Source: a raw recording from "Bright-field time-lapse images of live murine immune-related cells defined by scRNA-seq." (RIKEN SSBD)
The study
The depositors filmed single live mouse cells, then isolated each with an automated cell picker and profiled it by single-cell RNA sequencing, which gave its type. One set covers three cell lines (T cell, leukemia, hematopoietic progenitor); the other covers primary CD4+ T, CD8+ T and B cells.

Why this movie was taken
It is one of many recordings collected to pair label-free images with sequencing-defined cell types, and was not chosen for a particular event. The filmed cell was typed as leukemia line; the three lines were imaged as a mixture (inferred from the file name). Greyscale bright field, Nikon Ti2-E, 20x objective, one focal plane. Brightness is optical contrast and depends on focus; there is no reporter. 30 frames, 1 min apart, 0 to 29 min, none dropped or averaged. The field is a 32 x 32 µm crop, enlarged 4x to 0.08 µm per pixel with fixed contrast. It appears re-centred on the cell in each frame (inferred), so travel cannot be read and surroundings may shift. Any other cell in view is of unknown type. No treatment or control is recorded; medium, temperature and substrate are unknown.

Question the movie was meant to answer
What do the shape, outline and internal texture of this cell look like over 29 min, and do they, or its relation to anything beside it, change?

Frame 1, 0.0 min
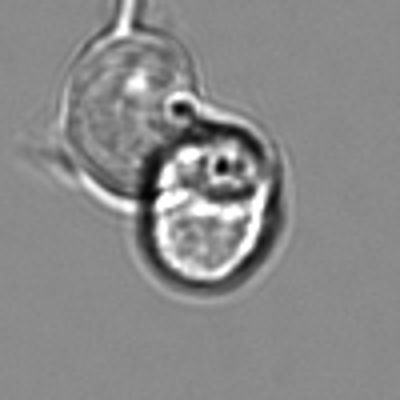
The filmed cell is a mouse leukemia-line cell, a blood-lineage cell that normally grows unattached, with a large nucleus, fairly little cytoplasm and an actin cortex under the membrane that sets its shape. The movie asks how stable its outline and contents are over half an hour, and whether its contact with a neighbour persists; sequencing supplies the identity that bright field cannot. The view centres on the denser of two cells, so I take that one as the leukemia cell for now.

At the start this dense cell is compact and strongly refractile, about 11 by 14 µm including its dark rim, with no obvious blebs or leading edge. It is finely textured at the end away from its neighbour; the end nearer the neighbour looks coarse and holds a dark-cored body.

The neighbour is a rounded, pale cell of similar size but unknown type, with a thin outline, a faint fringe and a narrow process leading away, which suggests a thin living cell. Its outline runs on past the contact and bulges beyond the dense cell's rim. The coarse compartment is therefore probably where part of the pale cell lies over or under the dense one, and the dark-cored body, with a similar particle at the junction about 6 µm away, may be the pale cell's granules. An inclusion in the dense cell would look similar, and adhesion, engulfment, a late division pair and chance contact all remain possible.

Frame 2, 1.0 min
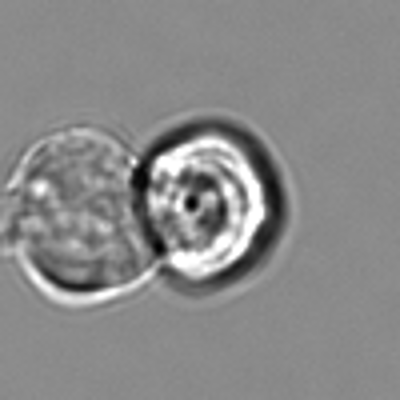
The dense cell and its pale neighbour stay joined while the pair turns by roughly 50 degrees in a minute. The neighbour's bright inclusion and the fringe on its far side swing the same way, so the pair is probably turning as a loosely held unit. Fluid drift or active crawling could drive this. Persistence of the contact through the turn argues against two cells merely touching by chance, and their centres remain about 10 µm apart.

The dense cell now looks rounder, and its finely textured end is reduced to curved bands along the side away from the neighbour, with a dark-cored body near its middle. Such bands are what crossed outlines would produce if the pale cell now overlaps more of the dense one, which needs no rearrangement of nucleus and organelles within a minute. Rolling of the dense cell out of the focal plane is the alternative. The junction particle is no longer distinct; it may contribute to the dark spot at one end of the contact, although overlapping rims could make that too. No uptake is demonstrated.

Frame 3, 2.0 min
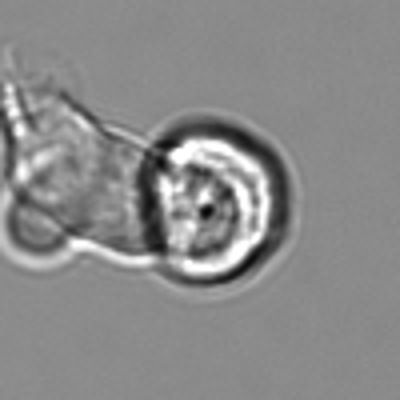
The pale cell reshapes within a minute while the dense cell largely holds its form, so the pair is mechanically lopsided. The pale cell's rounded body has become long and angular. Its nearly straight margins run into both ends of the contact, a beaded ridge or strand lies on its far side, and a smooth, rounded lobe about 5 µm wide sits beside it. The lobe may be a bleb, where pressure pushes membrane off the cortex, or a separate body touching it.

A thin living cell pulling with its actomyosin cortex would produce this shape, anchored to the dense cell at one end and protruding at the other. A limp, damaged cell stretched by flow or by attachment elsewhere could look similar, but is less likely to carry a beaded, ruffle-like margin.

The contact holds under this deformation and now looks straighter, about 8 to 9 µm long, which favours real adhesion. The dark-cored body and curved bands keep roughly their places inside the dense outline, so the probable overlap changed little. Nothing shows engulfment by either cell.

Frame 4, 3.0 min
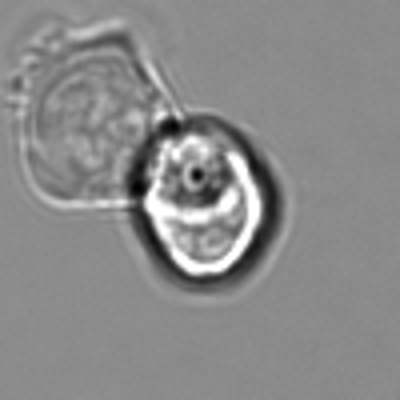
The pale cell spreads and partly slides across its dense neighbour, whose finely textured domain comes back into view. The dense cell is egg-shaped again, about 12 by 14 µm including its rim, and a bright curved band separates this domain from the coarse part holding the dark-cored body. The coarse part again faces the pale cell, so the band is probably the edge of the pale cell's overlapping end, and the textured cap the part of the dense cell left uncovered. A lasting internal polarity that shows when the cell rolls would look similar.

The pale cell broadens from its stretched form into a sheet-like body with a rounded, textured core, perhaps nucleus and surrounding cytoplasm. Its folded, beaded far margin resembles membrane ruffling, and its straight free edges look tensioned. This is probably a living, spreading cell, although flow could still deform a limp one. The smooth lobe is no longer visible; retraction or separation would explain that.

The contact survives, with the pair turned by about another 25 degrees, but no engulfment is evident.

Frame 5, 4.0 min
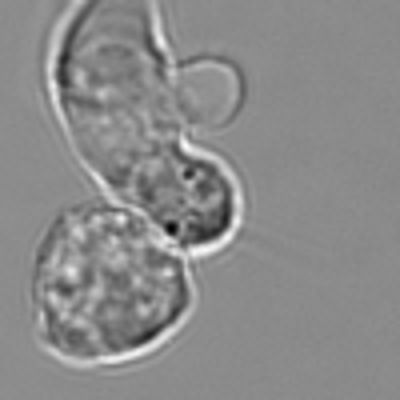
The pale cell stretches to at least 20 µm and uncovers its own rear, while the dense partner swings round beside it. The pair turns by roughly 65 degrees and the view re-centres on the pale cell's rounded end, about 8 to 9 µm wide, which merges without a boundary into a long, thin body running out of view. That end holds two dark-cored bodies about 4 to 5 µm apart. They match the kind of body seen inside the dense outline earlier, so the coarse compartment was probably this granule-bearing end lying across the partner.

The partner is now a granular cell about 12 µm wide, without its thick dark rim. Its size suits the earlier dense cell shifted in height rather than swollen or lysed. Replacement by another cell cannot be strictly excluded, because the view jumped.

The elongated cell carries a smooth, nearly empty lobe about 5 µm wide, probably a bleb: cortical pressure pushes membrane and fluid outward while organelles stay behind. It resembles the 2.0 min lobe, but shared identity is unproven. The partner keeps a distinct boundary along the contact, which favours apposition over fusion or engulfment there.

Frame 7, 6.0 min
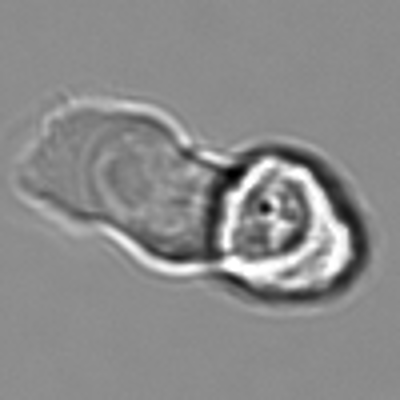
The pale cell behaves like an amoeboid crawler towing a compact partner. It first shortens into a rounded body about 11 µm wide, with a ruffled end opposite the junction and a granule-bearing lobe at the junction, and resorbs its clear lobe, supporting a bleb; it then re-extends to about 16 µm beyond the partner with a broad, thin front. Actin assembly at the front and myosin contraction at the rear probably drive this cycle, which a limp, depleted cell would not show.

The rounded end with two dark-cored bodies about 4 µm apart is probably this cell's rear, or uropod. At 5.0 min the partner's refractile rim crosses it, so that one granule lies inside the partner's outline and the other outside. The two cells are therefore stacked there, and by 6.0 min the overlap forms a coarse compartment like that seen up to 3.0 min, with one dark-cored body inside. Engulfment cannot be excluded, but no arms close around the rear.

The partner passes from granular to dense-rimmed over these two minutes while staying in contact, so one cell can take on either look. It is about 12 by 14 µm, as at 3.0 min. Which of the two was sequenced is uncertain, because the view has centred on each in turn.

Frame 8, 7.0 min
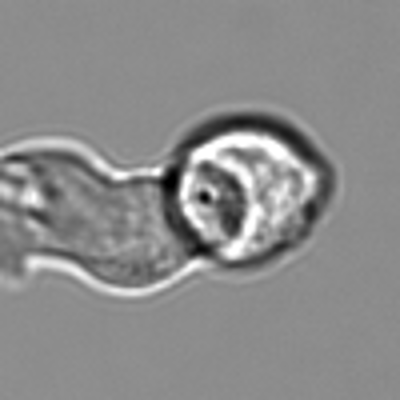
The two cells remain coupled as the pale cell keeps reshaping and the dense partner rotates or tilts behind it, turning the pair roughly 25 degrees. The pale cell's sides bend out of step, giving it a sinuous body that narrows toward the contact. Actomyosin contraction that shifts cytoplasm along the body would probably do this. Its far end now leaves the field, so length and front cannot be judged; bright folds there could be ruffles or another object.

In the dense cell, the compartment beside the contact narrows from about 7 to 5 µm along the pair's axis, while the granular cap widens again, as at 3.0 min. The compartment spans nearly the whole contact, and its dark-cored body stays about 2 to 3 µm from it. This fits the pale cell's rear end overlapping the dense cell and partly withdrawing, though tilt or an internal vacuole remains possible. Nothing here shows progressive engulfment.

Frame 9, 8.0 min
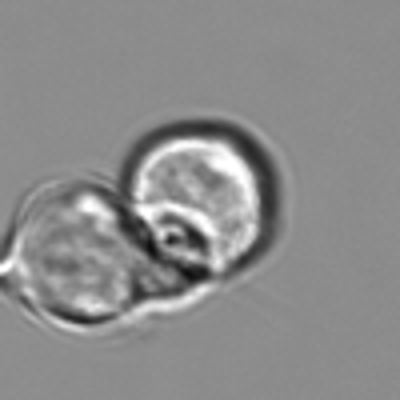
The pale cell contracts out of its sinuous, extended shape into a rounded body about 9 to 10 µm wide, repeating the shortening seen at 5.0 min. Actomyosin tension is probably gathering its cytoplasm, and perhaps its nucleus, into a thicker mass, as its stronger edge contrast suggests. A wedge of the cell still reaches along the dense partner, so adhesion holds while the body rounds. Its far side tapers to a strand that leaves the field: a retraction fibre, a narrow protrusion or a link to something unseen.

The contact swings about 30 degrees, and the dense cell's inner compartment turns with it, narrowing from about 5 to 4 µm. Its dark-cored body remains beside the contact, while the granular cap becomes larger and rounder and loses its pointed end. This fits a pale-cell tail overlapping the dense cell and being withdrawn. A vacuole held near the contact, or tilt, would look similar, but the shrinking compartment gives no support to progressive engulfment.

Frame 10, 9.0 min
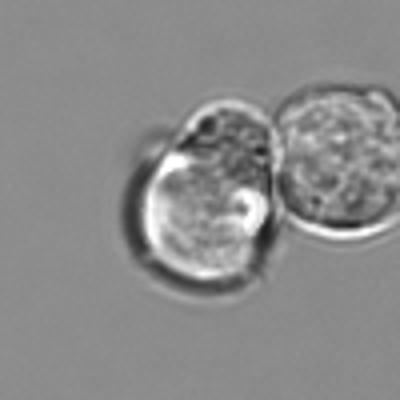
The two cells trade appearance without changing places: the pale cell rounds into a dense, thick-rimmed body while its partner becomes thin-rimmed and granular. The line joining them turns by only about 10 degrees, and the partner still lies on the same side; the view has simply re-centred on the pale cell. A third cell is possible in principle but is not needed. The pale cell has probably contracted into a thicker, taller mass, its far strand withdrawn.

A rounded lobe about 8 µm wide, packed with dark granules, stands at the contact, and the refractile rim breaks off on either side of its base. Clear fluid usually fills a fresh bleb, so this is more likely organelle-rich cytoplasm squeezed back by cortical contraction, the uropod already seen at 4.0 and 5.0 min. Two darker bodies in it lie 5 to 6 µm apart, as the paired granules there roughly did.

The overlap compartment is gone, so the rear has come off the partner and the cells lie side by side; a hooked bright body near the contact may be a membrane fold. A boundary still separates the neighbours, so neither fusion nor engulfment is shown.

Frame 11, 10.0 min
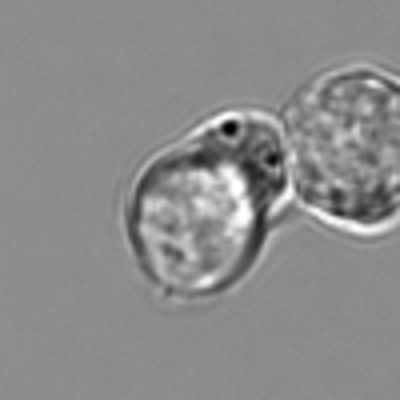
The crawler's granular lobe shifts toward the partner and blends into a thin rim around the dense body, so lobe and body belong to one cell. Two dark-cored bodies, probably vesicles, lysosomes or lipid droplets, move 1 to 3 µm with the lobe and stay about 4 to 5 µm apart, which suggests the cytoplasm travels as a unit. This is a polarized cell whose contracting cortex packs organelles into a uropod, with the 10 µm mottled mass perhaps nuclear; in migrating dendritic cells, lysosomes likewise gather in the uropod [PMC8184920]. One cell wrapped round another would also share an outline, but the only other cell in view lies outside it. Sharper cores and a thinner dark rim partly reflect tilt or focus.

The paired cores match those in the pale cell's rounded end at 4.0 and 5.0 min, in number and spacing, which supports following it as one cell throughout. The partner stays attached at the lobe, with a visible boundary, and gains a loose-looking fold on its far margin.

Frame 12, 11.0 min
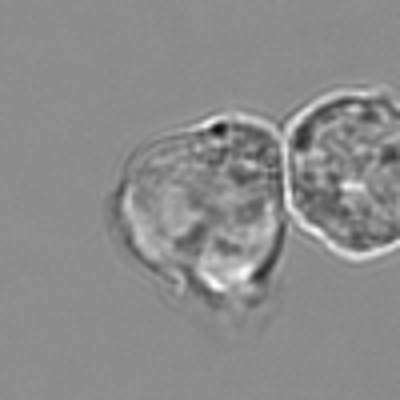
The crawler relaxes its two-part shape as the granular lobe broadens into the main body. The notch beside the contact has filled in, and the body has widened from about 11 to 13 µm. Easing of cortical tension at the lobe's neck would let cytoplasm and organelles spread back. One dark-cored body stays under the lobe's margin, while the one near the contact is no longer distinct. The shared outline fits a single lobed cell.

The mottled mass loses its sharp border and the dense rim breaks into segments, suggesting a thinner, flatter cell, though a focus shift contributes. Away from the lobe, the margin becomes notched and frayed, with faint projections that are probably ruffles or small blebs. Membrane damage is possible, but the retained internal texture argues against outright lysis.

The partner stays attached along a straight junction about 6 to 7 µm long, with a clear boundary and no sign of fusion.

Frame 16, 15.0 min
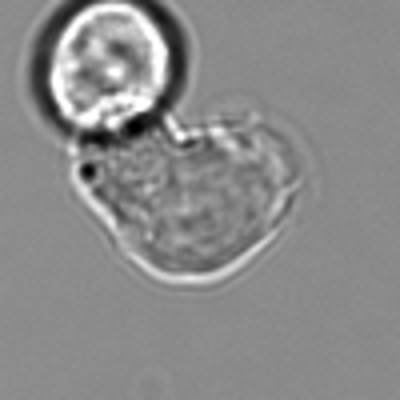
The crawler now moves as a polarized amoeboid cell with its granule-rich rear still stuck to the partner. Its thick, bright front half thins by 13.0 min as a faint fan spreads beyond it, probably an actin-driven lamellipodium. The cell then stretches from about 16 to 20 µm by 14.0 min, so the frayed margin at 11.0 min was probably an emerging front, not damage.

In the last minute the front swings by roughly 80 to 90 degrees, the pair's axis turning by about 65 with it, and the cell broadens and bends. Two refractile bodies 4 to 5 µm apart, perhaps lipid droplets or lysosomes, mark the rear as a uropod at 13.0 and 14.0 min; one remains distinct at 15.0. Their switch from bright to dark reflects height or focus.

The partner gains a thick rim while the crawler's stays thin, so it has probably been lifted or tilted, and it now partly overlaps the crawler's rear. It stays attached across the change, which again suggests that one cell can look either dense or granular. The view is centred on the crawler here, but that alone does not make it the sequenced leukemia cell.

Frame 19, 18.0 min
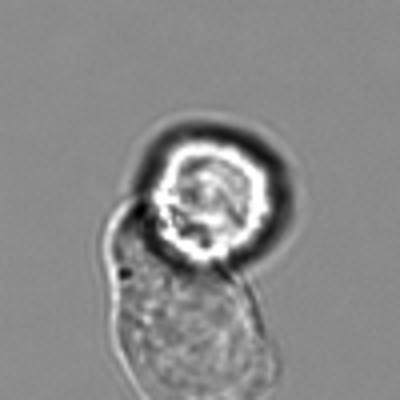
The crawler runs through another extend-and-contract cycle while its granule-rich rear stays stuck to the partner. By 16.0 min the sideways fan is gone and the cell is about 20 µm long, with a notch separating its rear lobe from the body and a ruffled tip pointing away from the contact. It then shortens to about 17 µm, leaving a stiff 3 µm spike at that tip, probably a retraction fibre left as the front was pulled in by myosin contraction. Two dark granules lie in the rear lobe, about 5 µm apart. By 18.0 min the cell is long and smooth-sided again, though its front lies outside the view.

The partner's thick rim thins on the side facing the crawler at 17.0 min, where its interior turns granular, and is thick all round again at 18.0 while it stays attached. It is probably tugged and tilted, so that one flank comes level with the crawler. It now overlaps the crawler's rear, with no sign of uptake.

The view now centres on the partner, so its centring cannot tell which cell is the sequenced leukemia cell.

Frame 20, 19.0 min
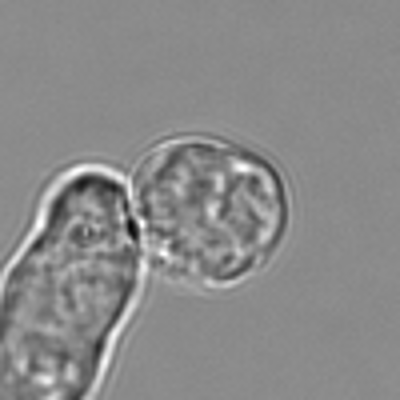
The crawler's rear and its partner go from stacked to side by side, and their adhesion survives. The partner no longer overlaps the rear and touches its flank along about 5 µm, with the rounded rear tip free beyond. The pair's axis swings by roughly 50 degrees, probably because the crawler pulled and pivoted while the sticky patch held, although drift could also turn the pair. A distinct boundary gives no sign of uptake.

The partner's thick refractile rim gives way to a thin one in a minute while its diameter changes by only about 1 µm, so marked swelling or flattening is unlikely. It may have slid off the crawler's back and dropped to another height. The crawler's own bright edge strengthens meanwhile, as it would if the focal plane moved relative to both cells, so a simple refocus explains the rim equally well. The partner's coarse interior is consistent with the dense and granular looks being one cell.

The crawler remains polarized, narrowed to about 10 µm, with a faint neck before its rear lobe. A ring-like body and a dark body at the contact may be its two uropod granules, though overlapping membranes could make the latter.

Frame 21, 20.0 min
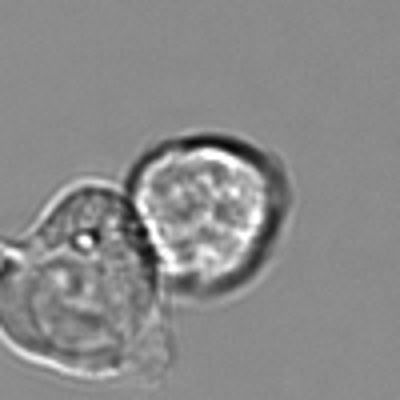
The crawler contracts from a column about 10 µm wide into a broad body about 13 µm across, another turn of its extend-and-contract cycle. Actomyosin tension probably draws cytoplasm and nucleus toward the anchored rear. A rounded outline about 7 µm wide with banded contents now lies just ahead of the granular rear lobe, probably the nucleus, with a bright refractile granule behind it, as expected in a crawling leukocyte with a uropod. A thin, almost organelle-free flap spreads from the flank beyond the contact, perhaps a small lamellipodium or a collapsing bleb. The cell also bends out of view on the opposite side, so its new direction is unclear.

The partner stays attached along a flattened contact of about 7 µm, with no sign of uptake. Its thick rim returns while the crawler's bright edge weakens, reversing the last minute, and its diameter changes by only about 1 µm. A focus shift would alter both cells in this way, so no change of state in the partner is needed; a rise of the partner alone is the alternative.

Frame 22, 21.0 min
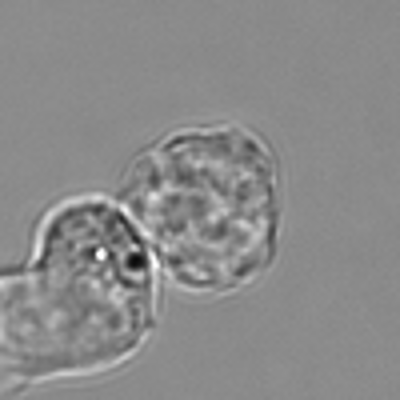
The crawler re-extends from the broad, contracted shape of the last minute. Its body is a column again, about 8 to 9 µm wide, running out of view away from the partner, while the granule-rich rear stands off to one side as a rounded lobe behind a sharp notch. Renewed pushing at an unseen front, with cortical tension holding the rear, would produce this bent shape. The flank flap is gone and only a small point remains there, so it was a short-lived protrusion or bleb that the cell withdrew or smoothed into its edge. The probable nucleus no longer has a distinct outline, having moved forward or lost contrast.

A dark round body now lies clearly inside the crawler's boundary at the contact, with the bright granule about 3 µm away. This supports two uropod granules and weakens the membrane-overlap explanation at 19.0 min.

The partner stays attached along about 6 µm, with a boundary and no sign of uptake. Its rim thins while the crawler's edge strengthens, again reciprocal, favouring a focus shift over swelling.

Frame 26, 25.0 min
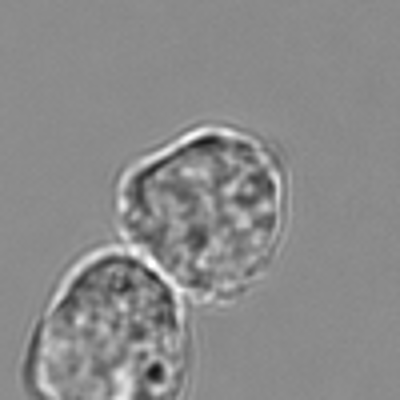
The crawler dissolves its bent, two-lobed shape and turns its body in line with the contact. By 22.0 min the notch has filled and a ruffled fold marks its outer flank; another frayed protrusion, on the opposite flank about 8 µm from the contact, is largest at 23.0 min, then goes, leaving a smooth egg-shaped body about 12 µm wide. Actomyosin tension at the rear neck has probably eased, letting cytoplasm spread. The two granules separate from 3 to about 6 µm by 23.0 min, and in the last minute the dark one moves about 5 µm away from the contact, suggesting the uropod is loosening or contents are flowing forward. The bright granule probably dims in place.

The partner gains a thick rim at 23.0 min while the crawler's edge and bright granule stay sharp, so it probably rose or tilted by itself; this weakens my uniform focus-shift explanation. Its margin turns scalloped at 24.0 min, then partly smooth, as small ruffles or blebs would, so the partner is probably active too. The roughly 6 µm contact persists without uptake.

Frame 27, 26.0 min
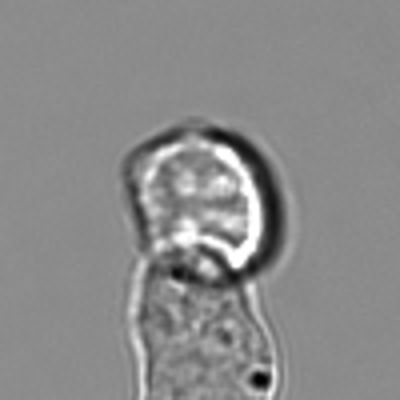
The crawler re-extends, and its leading or trailing end stacks against its partner again. Its smooth, egg-shaped body, about 12 µm wide, becomes a gently waisted column of about 8 to 10 µm that runs out of view, as expected if cortical tension squeezes cytoplasm along the body. The pair's axis turns by roughly 35 degrees, so adhesion holds through another pivot. The dark granule stays about 8 µm from the contact.

The partner keeps its 13 µm diameter but regains a thick refractile rim while the crawler's edges stay crisp, so it has probably risen or tilted onto the crawler's end. Their outlines cross, enclosing a lens about 8 µm wide and 3 µm deep beside a dark spot. This closely recalls the compartment seen up to 8.0 min, strengthening the overlap explanation over a vacuole. The spot could be the second granule or crossed membranes, so whether the granule-marked rear lies at the contact is open. No crawler arms extend around the partner, so uptake remains unsupported. The partner's scalloped margin is no longer seen, though defocus could hide it.

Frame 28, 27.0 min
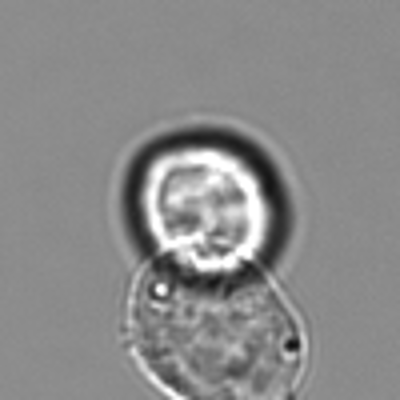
The crawler contracts again and spreads sideways. Its waisted column, 8 to 10 µm wide, becomes a rounded body about 14 µm across that narrows toward both the contact and its far end. Cortical tension probably shortens the cell and pushes cytoplasm outward. The dark granule comes from roughly 8 to about 6 or 7 µm from the contact, as shortening would predict, so its forward displacement was partly reversed.

A bright, dark-ringed granule sits just behind the contact, about 2 µm from where the dark spot lay at 26.0 min. It is probably the other uropod granule at a different height, so part of the granule-marked rear lies at the contact while the dark granule remains at the flank.

The partner loses its flattened flank and rounds up, with a thick rim nearly all the way round, so it has probably risen, tensed, or both. The lens at the contact gives way to a dark, uneven band crossed by the crawler's margins, which suits a changing overlap better than a vacuole. Adhesion persists, and no arms enclose the partner.

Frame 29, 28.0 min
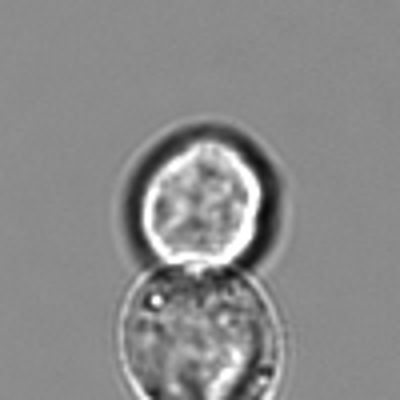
The partner slides or tilts off the crawler's end, so the pair goes from partly stacked to nearly end to end without letting go. The crawler's margins no longer run across the partner. The uneven dark band has given way to a flattened interface about 5 to 6 µm long, with a small bright body at its middle: a granule, a membrane fold or a leftover overlap. The curved band inside the partner's base has also gone, leaving an even mottled texture, which again favours overlap over a vacuole and gives no sign of uptake.

The partner was round but now tapers away from the contact, where its rim thins. Local cortical weakening or a small protrusion could do this, though tilt is possible.

The crawler becomes a smooth oval about 13 µm wide. A sharp curved boundary appears inside, perhaps the nuclear edge or a membrane fold. The bright granule stays about 3 µm from the contact while the flank granule, probably the same one, moves 2 to 3 µm away. Contents are probably shifting, and with its granules apart the cell shows no clear uropod.

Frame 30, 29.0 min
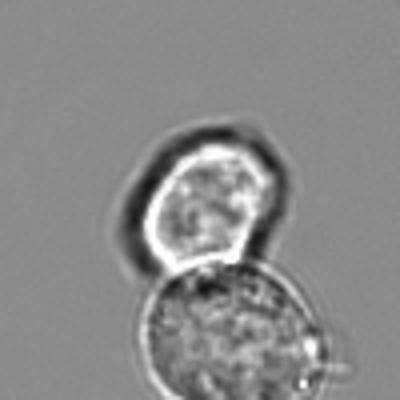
The partner deforms against its anchor while the crawler rounds into a fuller body, about 14 to 15 µm wide, probably as cortical tension gathers its cytoplasm. The pair still holds at a contact about 6 µm long. The interface now follows the crawler's convex end, so the partner seems the more compliant side there. The partner leans, losing its distal taper, and its refractile rim breaks on one flank beside a faint, shallow bulge. That fits a small bleb or ruffle where the cortex weakens, though rolling could have carried the earlier thin-rimmed tip there.

The bright granule behind the contact is no longer distinct, while two bright bodies sit at the crawler's free flank beside a thin spike about 2 to 3 µm long, probably a retraction fibre or filopodium. One lies within 2 to 3 µm of the flank granule's last position and is probably that granule at another height; the other could be a fold at the spike's base or the missing granule carried across by rolling. So a new rear may be forming away from the contact, but this is not established. The sharp inner boundary has also gone, favouring a transient fold over a nuclear edge. The recording ends with the adhesion intact and uptake unsupported.

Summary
Two blood-lineage cells stay stuck together while one crawls and pulls. The crawler moves like an amoeboid leukocyte: actin assembly probably pushes a thin, ruffled front, and actomyosin contraction gathers cytoplasm toward a granule-rich rear, or uropod. It is rounded at 0.0 min, stretched to at least 20 µm at 4.0, shortened at 5.0, extended with a broad front by 6.0, contracted at 8.0–9.0, then about 20 µm long at 14.0 and 16.0. It shortens at 17.0 and 20.0, re-extends at 21.0 and 26.0, and is rounded again at 29.0. Lobes, flaps and spikes come and go within minutes. The rear usually lies at the contact; from 25.0 min one granule stays 6 to 9 µm away from it, so this polarity may be loosening.

The partner keeps a more compact body, about 12–14 µm across, while it is turned, tilted and locally deformed. Crossing outlines at 0.0, 5.0–8.0 and 26.0 min indicate that the crawler's end and the partner sometimes stack; the coarse compartment of the first minutes is probably this overlap. No progressive engulfment or fusion is seen. The view jumps between the cells at 4.0 and 9.0 min, but the paired granules, 4 to 6 µm apart at 4.0–5.0 and 9.0–17.0 min, and the pair's almost unchanged orientation at 8.0–9.0 support following the same two cells.

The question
The movie answers this partly. Shape, outline and texture all change: one cell cycles between rounded and extended (0.0, 6.0, 21.0, 29.0 min), while the other stays compact but alternates between a thick refractile rim with a bright interior and a thin rim with a mottled one (6.0, 21.0, 29.0). A contact is visible throughout, but its angle and overlap change, from stacked (6.0, 26.0) to side by side (21.0) and nearly end to end (29.0). The movie cannot say which cell is the sequenced leukemia cell. The view centres on the compact partner in a little over half the frames, including all of the last twelve, and on the crawler in about a third. In five companion recordings, two of three typed as leukemia show a cell that elongates with a narrow rear lobe, while one T-cell and one progenitor recording stay nearly round; this hints that the crawler could be the leukemia cell, but the sample is far too small to decide or to show what is typical.

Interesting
1. The adhesion apparently survives repeated pulling and pivoting, with the pair turning by about 50 to 65 degrees within single minutes. T-cell uropods are rich in adhesion receptors such as PSGL-1 [PMC3619129], so a sticky rear is plausible; integrin binding or a link left from division are others. I am fairly confident the contact lasts, but not of its cause. Blocking antibodies, midbody staining, and longer recordings would separate these; sequencing both cells would show whether they are the same type.

2. The crawler extends and contracts every few minutes without releasing its partner. A rear that cannot detach may trap it in this cycle, or the cycle may be intrinsic; a companion leukemia recording shows an unattached cell also changing shape repeatedly, which favours the latter. The shape changes are clear, but the mechanism is a guess. Compare single and paired cells using an actin reporter, with Arp2/3 or ROCK inhibition.

3. The partner's rim switches within a minute while its diameter changes by only about 1 µm (thick at 18.0, thin at 19.0, thick at 20.0 min). Focus, tilt or height is more likely than a change of state; confidence is moderate. From 18.0 to 21.0 min both cells' edges change as a focus shift would make them, but at 23.0 the partner changes in the opposite sense, so it probably also moves by itself. Z-stacks or quantitative phase imaging would tell, and matter because one cell could be classed as two types from its appearance.

